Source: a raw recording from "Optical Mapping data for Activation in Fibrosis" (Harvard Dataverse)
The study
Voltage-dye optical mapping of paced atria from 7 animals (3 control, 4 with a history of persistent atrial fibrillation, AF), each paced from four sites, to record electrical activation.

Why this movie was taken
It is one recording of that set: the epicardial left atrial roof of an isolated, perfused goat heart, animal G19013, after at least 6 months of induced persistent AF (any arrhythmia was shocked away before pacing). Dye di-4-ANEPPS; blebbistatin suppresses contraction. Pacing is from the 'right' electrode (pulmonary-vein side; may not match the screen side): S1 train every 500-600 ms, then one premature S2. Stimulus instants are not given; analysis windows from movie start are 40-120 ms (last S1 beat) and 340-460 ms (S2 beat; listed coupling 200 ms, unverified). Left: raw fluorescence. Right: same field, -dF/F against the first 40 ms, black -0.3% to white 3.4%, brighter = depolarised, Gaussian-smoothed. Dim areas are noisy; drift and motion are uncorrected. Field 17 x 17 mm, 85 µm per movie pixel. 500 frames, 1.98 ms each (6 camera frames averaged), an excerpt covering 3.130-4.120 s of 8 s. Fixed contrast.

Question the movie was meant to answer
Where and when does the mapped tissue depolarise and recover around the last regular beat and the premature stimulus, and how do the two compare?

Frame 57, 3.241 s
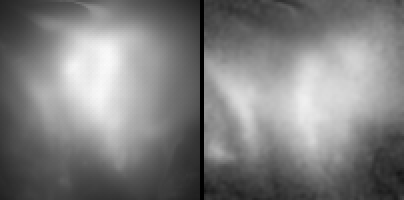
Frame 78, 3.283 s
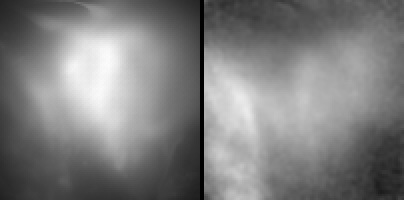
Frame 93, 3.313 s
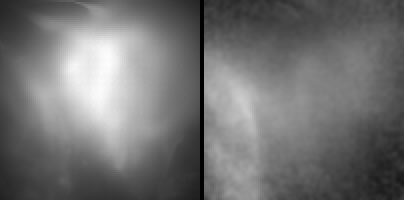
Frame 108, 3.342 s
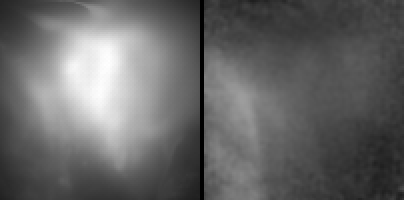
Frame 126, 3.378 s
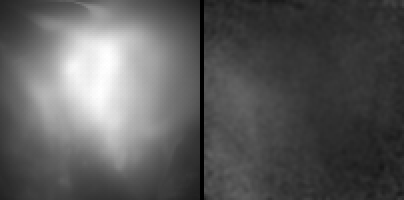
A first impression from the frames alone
A fixed line turns a 3-4 ms activation step in S1 into a pause of about 20 ms in S2. Seen: the same curved outer edge separates bright from dark tissue in both beats. After S1 the outer tissue catches up within milliseconds. After S2 it remains dark at 3.547-3.553 s and is largely filled only by about 3.572 s, with the edge creeping only 1-2 mm meanwhile. Established: conduction across weak junctions or abrupt changes in fibre direction becomes more vulnerable when sodium current is reduced. The outer tissue had more time since S1 than the centre did, so prematurity alone should slow it less; its longer S1 repolarisation could partly offset that. Inference: a structural weak link with low conduction reserve lies here, possibly fibrosis. Later diastolic frames show motion outlining the streak, but more faintly than the beats do.

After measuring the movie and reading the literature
Early heartbeat pauses at a line in atrium
In one goat atrium with a history of fibrillation, a premature beat is held up by about 20 milliseconds at a curved line where the regular beat shows only 1-3 milliseconds, and the tissue beyond starts first near one low spot; how the wave gets past the line is not settled.

The tests that would settle the mechanism, namely other pacing sites, other coupling intervals, depth-resolved mapping and histology, could not be run. The claim kept is limited to one premature and one regular beat in one heart.

What is seen: a curved streak lies at the left of a goat left-atrial roof after six months of fibrillation. On the regular beat, tissue outside the streak fires 1.6±0.3 ms after it (3.3 ms at the top, about zero at the bottom). On the premature beat the difference is 22.6±0.6 ms, present in 10 of 10 sampled rows at 13.5-28 ms and concentrated in about 0.3 mm. Motion is negligible. Synthetic waves with this movie's noise return an imposed step of this size correctly, and neither smooth conduction nor 40% simulated scatter makes one. The first reader's premature-beat pause is therefore real. That the regular-beat step lies on the same line is only partly shown: it coincides within 3 pixels in 46% of 46 rows, because there is hardly a step to locate.

How the wave passes is less clear. Activity on the premature beat weakens, without vanishing, between 412 and 424 ms, then surges outside the line to 438 ms. The first outer upstrokes lie at rows 84-90, and spread from there is both outward and upward. Beside the line the outward part dominates, and tissue farther down fires later, not earlier. These results argue against my earlier reading of a wave turning round the lower end. They leave a local gap or deep entry (about 55%) against slow crossing with an uneven delay (about 35%).

The inference of a fibrotic weak link is untested. The wave's route also differs between beats: on the regular beat the centre fires nearly at once, while on the premature beat the front crawls in from the right. A faint hint that outer tissue on the regular beat is excited independently is 2-3 SD, below one frame, and reverses at the bottom. Incomplete recovery is not a sufficient explanation, since the outer interval is longer. A ridge in the raw image lies near the line.

Elsewhere, 1 of 2 other AF hearts with a premature beat shows a growing step, one shows little growth, and 0 of 2 controls show a line.

The nearest paper, Lange 2021 (PMC8496790, opened), analysed this dataset and reports slow regions that enlarge with prematurity in AF goats, plus an S2-only oblique line of block from another pacing site. What remains new is one measured example and its order of entry: a new case of a known kind.

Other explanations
1. First reader's weak link crossed by the same front in both beats, slower in S2: about 35%. For: outward spread beside the line in S2 (-0.49±0.08 ms/px). Against: earliest entry is local, and uniform straight crossing gives zero strip slope in the synthetic test against -0.26±0.03 observed. A delay varying along the line would pass that test.
2. Different wavefront routes in S1 and S2: about 50% as a contributor. For: S1 centre fires almost at once (mostly 96-101 ms along row 50) while S2 crawls in from the right (364-386 ms); S1 outer tissue hints at travel toward the line. Against: the S1 hint is 2-3 SD, below one frame, one beat, and reverses below row 88.
3. Incomplete recovery outside: about 25% as a contributor. For: 14-31% residual signal. Against: longer interval outside than on the streak; residual includes optical foot or scatter.
4. Two layers or sheets imaged together: about 35% as a contributor. For: two-component upstrokes near both lines, raw-image ridge. Against as the whole cause: 40% simulated scatter neither makes nor removes a step. That scatter model is simple and single-layered.
5. Motion, drift or averaging: <3%.

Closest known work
PMC8496790 (opened, full text): nearest. Same dataset; S2-enlarged slow areas and an S2-only oblique line of block in AF goats, direction-dependent. Left as new: only the measured step at one line in one right-paced heart and the order of entry beyond it.
PMC7074567 (opened, passages): human right atrium; atrial extrasystoles lengthen block lines and endo-epicardial asynchrony. Same principle, different method.
PMC4593299/PMC4533242 (abstract only): premature stimulus forms unidirectional block at a thickness change in infarct border zone.
PMC9988743 (abstract only): conduction delay and block in sinus rhythm and extrasystoles in AF patients.
PMC4729779 and PMC7496276 could not be opened.

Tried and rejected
- 'Wave goes round the lower end and fills bottom to top': in my first draft; withdrawn after plane fits showed a mixed outward and upward spread and later firing below row 92.
- 'Upstroke activity dies on the line': withdrawn; the minimum is 0.12 against noise 0.029.
- 50% crossing times: biased by scatter and double upstrokes.
- Motion: rejected.
- Longer outer refractoriness alone: not supported, not excluded.
- Automatic 45-63 ms steps in G19004: not trusted; traces at x=50 show slow S2 upstrokes from 275 to about 340 ms and a separate one at 360 ms.
- Projection, averaging, excerpting: 2 ms frames and about 1 px smoothing cannot create a 20 ms step, and changing smoothing leaves the fitted directions similar. They do limit S1 differences of 1-3 ms. A single surface view mixes depths. The excerpt holds one S1 and one S2, so beat-to-beat repeatability is unknown.

